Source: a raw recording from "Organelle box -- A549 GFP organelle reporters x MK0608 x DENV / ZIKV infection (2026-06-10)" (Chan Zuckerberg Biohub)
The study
Live A549 human lung adenocarcinoma cells carrying a GFP organelle marker and an mCherry virus reporter are filmed with or without dengue or Zika virus, and with MK-0608, an inhibitor of viral genome replication, or DMSO vehicle.

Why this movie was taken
It is one field of many in a systematic collection, not chosen for what it shows. These cells are uninfected and treated with 30 uM MK-0608. Top left: GFP-SEC61B (endoplasmic reticulum). Top right: label-free phase, one plane. Bottom left: mCherry pAL17, a ZIKV translocation sensor; from general knowledge, such sensors are ER-anchored and enter the nucleus once cut by viral protease. Bottom right: merge, GFP green, mCherry magenta. Spinning-disk confocal; 0.352 µm per pixel; 4 frames at 0, 6, 12 and 18 h after the first frame. Time of drug addition is not stated. GFP is a maximum projection that may not span the cells' depth; the mCherry projection is not stated. Fluorescence is reduced in size, with gamma 0.7 and fixed contrast; bright parts can saturate. Bleaching, drift and focus are uncorrected. Cells can move, divide or detach unseen between frames.

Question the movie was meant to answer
In uninfected, MK-0608-treated cells, do the ER marker, the sensor's distribution, and cell shape or number change over 18 h, and if so, how?

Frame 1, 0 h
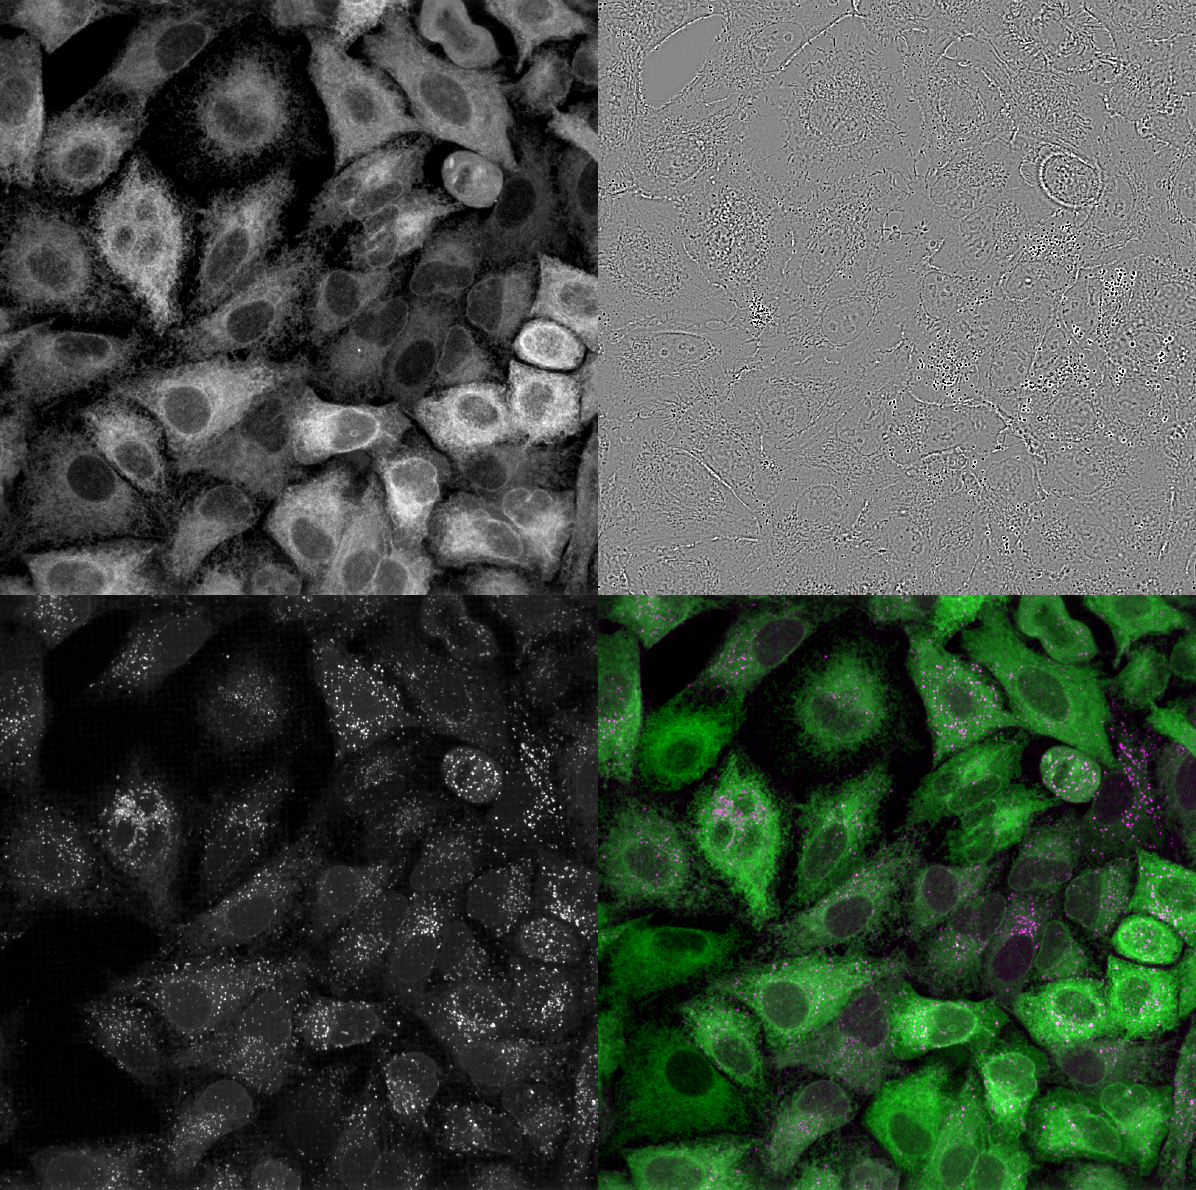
These A549 cells form a lung-derived epithelial layer whose ER, marked by the translocon subunit SEC61B, is where secretory and membrane proteins are made. Flaviviruses also translate their polyprotein and replicate on this membrane, which is why the ER is paired with a protease sensor. MK-0608 is a nucleoside analogue aimed at the viral RNA polymerase. With no virus there is neither polymerase to block nor protease to cut the sensor, so this field tests whether the drug alone disturbs the cells and how the uncut sensor behaves.

The layer looks largely healthy: most cells are spread, with ER dense around the nucleus, thinning to a lacy network at the edges and continuous with the nuclear envelope. Several cells instead hold a dense ER mass against an indented or lobed nucleus, so this arrangement is part of the starting state. SEC61B levels differ widely between neighbours, probably through unequal expression. One rounded cell, sharply outlined in phase, has ER surrounding a dark central bar, consistent with mitosis; a second, drawn in at its waist, has ER around an elongated dark zone and may be dividing too. Another cell contains several nuclear profiles, suggesting multinucleation or a lobed nucleus.

The sensor lies mostly in cytoplasmic puncta, with only faint signal over nuclei and very little in some cells. No strong nuclear accumulation is evident, as expected without protease. The puncta may be lysosomes, where mCherry often survives degradation [PMC10085801], or sensor aggregates; no marker here separates these.

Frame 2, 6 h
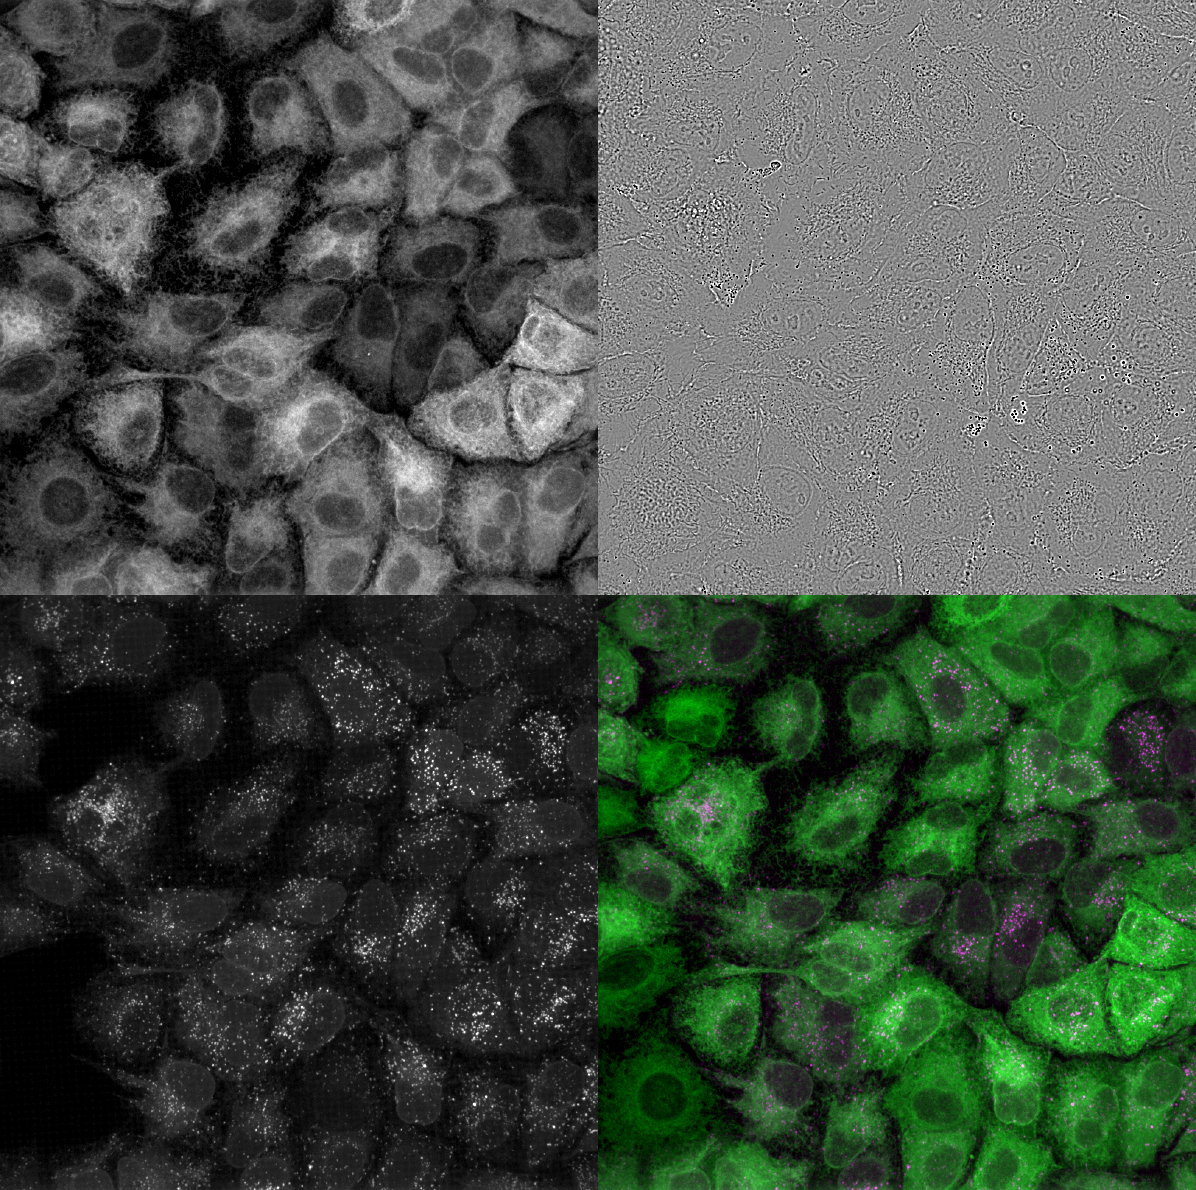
The layer keeps growing and rearranging, so uninfected cells are still cycling in MK-0608; visible nuclei rise from about 47 to 58. The rounded cell seen earlier is gone. In its place sit two adjoining spread cells sharing its dense sensor puncta, most simply its daughters, which supports the mitosis reading. The cell drawn in at its waist has gone too, and several cells of similar SEC61B level crowd its site, probably including its daughters. The isolated spread cell and a nearby sensor-poor, SEC61B-bright cell have each probably given rise to a pair too, since each is replaced by two smaller cells with matching reporter levels. Six-hour gaps leave migration possible.

Cells have also spread into the bare patch at the upper left and pack more closely elsewhere. One cell draws its ER into a long thin process, perhaps a trailing tail.

The ER still forms dense perinuclear sheets and a lacy periphery, with no obvious collapse or vacuolation. The sensor remains punctate, without clear nuclear accumulation. The multinucleate-looking cell persists, its puncta clustered between nuclear profiles, possibly around the centrosome, where lysosomes often gather.

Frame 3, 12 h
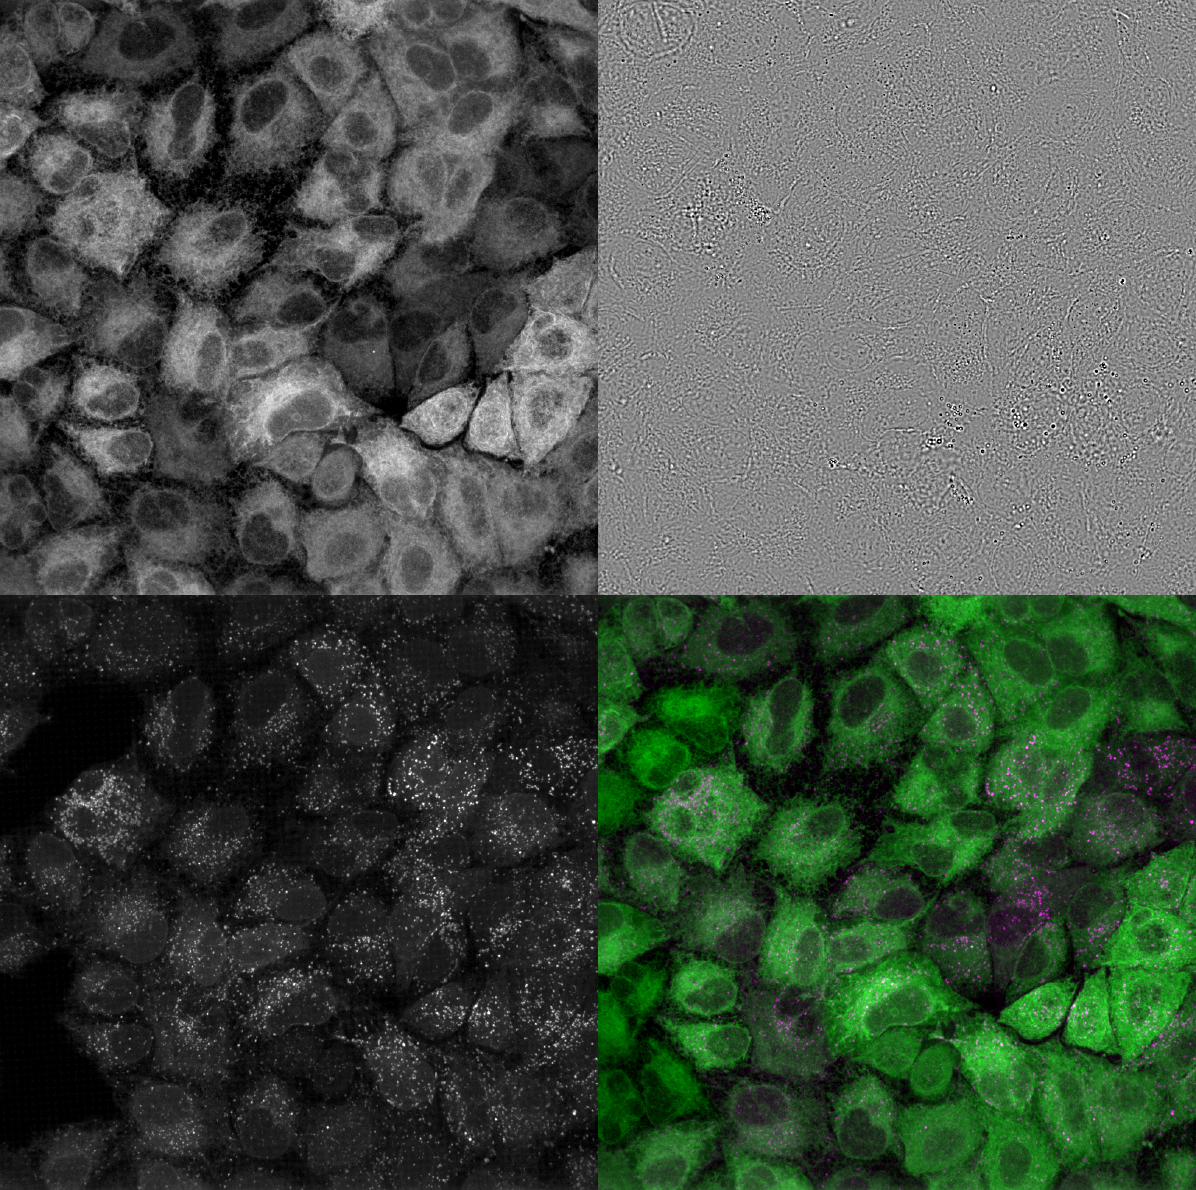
The uninfected cells keep proliferating in MK-0608, with about 68 visible nuclei against 58 at 6 h. The freshest division is a pair of cells near the upper left that share one rounded outline, sharp in phase, with a straight seam between their two nuclei; a single cell sat there at 6 h. Several other large cells are each replaced by two smaller ones with matching reporters, most simply daughters: the puncta-rich cell near the upper edge, the cell beneath the thin ER process, the widest cell of the SEC61B-bright cluster at the right, now two compact wedges, and two large sensor-poor cells, though rearrangement is possible between frames. That process is gone, and two separate cells lie where its two-nucleus owner sat, so the tail has probably retracted.

The puncta-rich pair seen earlier now shares one compact outline with a seam between its nuclei, suggesting overlap or close apposition rather than fusion. The multinucleate-looking cell survives, its puncta now spread around the nuclear profiles, which weakens the idea of a stable centrosomal cluster.

The ER keeps its perinuclear density and lacy edges, and masses beside lobed nuclei persist in a minority. The sensor stays mostly punctate, without strong nuclear accumulation. Its brightest puncta have dimmed since 0 h, including over the first interval when phase contrast held steady, so focus alone does not explain it; bleaching, or puncta shared out at division, could contribute.

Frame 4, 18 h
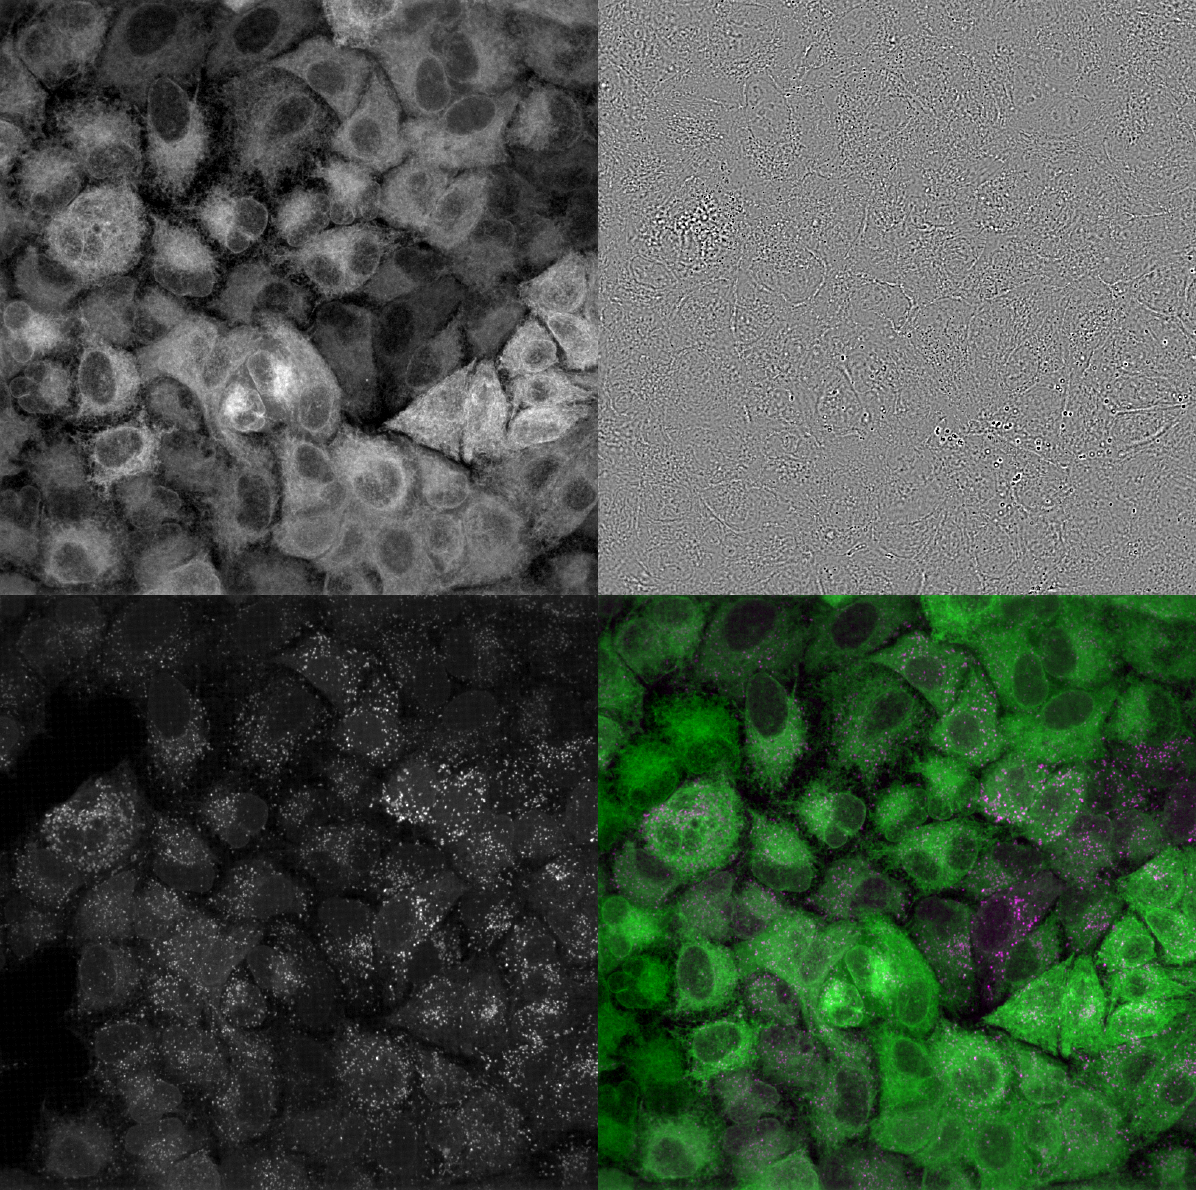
The uninfected layer is still crowding, with about 74 visible nuclei against 68 at 12 h and almost no open space left within the layer. Several smaller cells, scattered through the centre and left, carry a dense SEC61B mass beside an indented or subdivided nucleus. The same arrangement was present in a minority of cells in every earlier frame, and ER around the nuclei is on average no more lopsided now, so this is not a new change in the ER. Vehicle-treated uninfected fields of the same experiment show it from 0 h as well, so it does not need MK-0608. Crowding that thickens small cells, or nuclei reforming unevenly after mitosis, could produce it.

The wide cell with a dense SEC61B mass near the centre is gone. Near its place two compact, SEC61B-bright cells face each other across a narrow seam that phase also shows, probably daughters. One has its nucleus pressed along the seam with the ER mass behind it. They adjoin or overlap a large sensor-poor cell. The bright pair at the right has become about four smaller cells, while the compact wedge-shaped cells beside them have respread.

The multinucleate-looking cell survives with a rounder outline. The sensor remains punctate without strong nuclear accumulation, so there is still no evident sensor cleavage.

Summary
The ER of these uninfected A549 cells, marked by SEC61B, surrounds the nucleus and extends as a lacy network. The virus sensor should stay uncut without viral protease, and MK-0608 has no viral polymerase to block. At 0 h the cells are mostly spread; one rounded cell looks mitotic and a second, drawn in at its waist, may be dividing. By 6 h two adjoining cells with similarly dense sensor puncta occupy the rounded cell's place, probably its daughters. At 6 and 12 h more large cells are replaced by smaller pairs with matching reporters, and at 12 h one rounded pair still shares an outline with a seam between its nuclei. Visible nuclei rise from about 47 to 58, 68 and 74, so the population most likely keeps cycling. Movement between frames means individual lineages are inferred. Throughout, a minority of cells carry a dense ER mass beside an indented or subdivided nucleus, while most keep the usual layout. The sensor remains mainly in cytoplasmic puncta, and some cells, especially along the left edge, show almost none.

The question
Largely answered for this field. Cell number rises by roughly half, judged from visible nuclei, and cells become smaller and more crowded; division is the simplest cause, with migration contributing. The ER shows no general change of shape, collapse or vacuolation. The sensor keeps its punctate cytoplasmic pattern, and diffuse nuclear signal does not build up; in a Zika-infected vehicle field of the same experiment it clearly does, so such a change would have been seen. The brightest puncta dim steadily, as they also do in uninfected vehicle fields, so this need not be a drug effect; bleaching or dilution by division are likely. Vehicle fields also crowd and contain the same ER masses beside lobed nuclei. With few fields and no time of drug addition, a modest effect of MK-0608 on division rate cannot be excluded.

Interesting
1. Some cells pair a juxtanuclear ER mass with an indented or subdivided nucleus, in every frame here and in vehicle fields. This could reflect nuclei reforming unevenly after mitosis, crowding, or a trait of this cell line. I am confident of the pattern and that it does not need the drug, unsure of the cause. DNA, lamin and centrosome labels with frequent imaging would separate these.

2. The multinucleate-looking cell survives 18 h without visibly dividing while neighbours apparently do. It may be arrested after failed cytokinesis, or have one lobed nucleus. Its persistence is fairly certain, its arrest is not. DNA and membrane labels with a cell-cycle reporter would test this.

3. Many nuclei carry faint, diffuse sensor signal without virus, about as bright as the cytoplasm around them, and vehicle cells show it too. This could be out-of-focus light, or mCherry released by host proteolysis, with lysosomal turnover making the puncta; mCherry resists lysosomal proteases [PMC10085801]. I am confident of the puncta, less so of true nuclear signal. Sensor-free and uncleavable controls, optical sections, LAMP1 co-labelling and mCherry immunoblots would help.

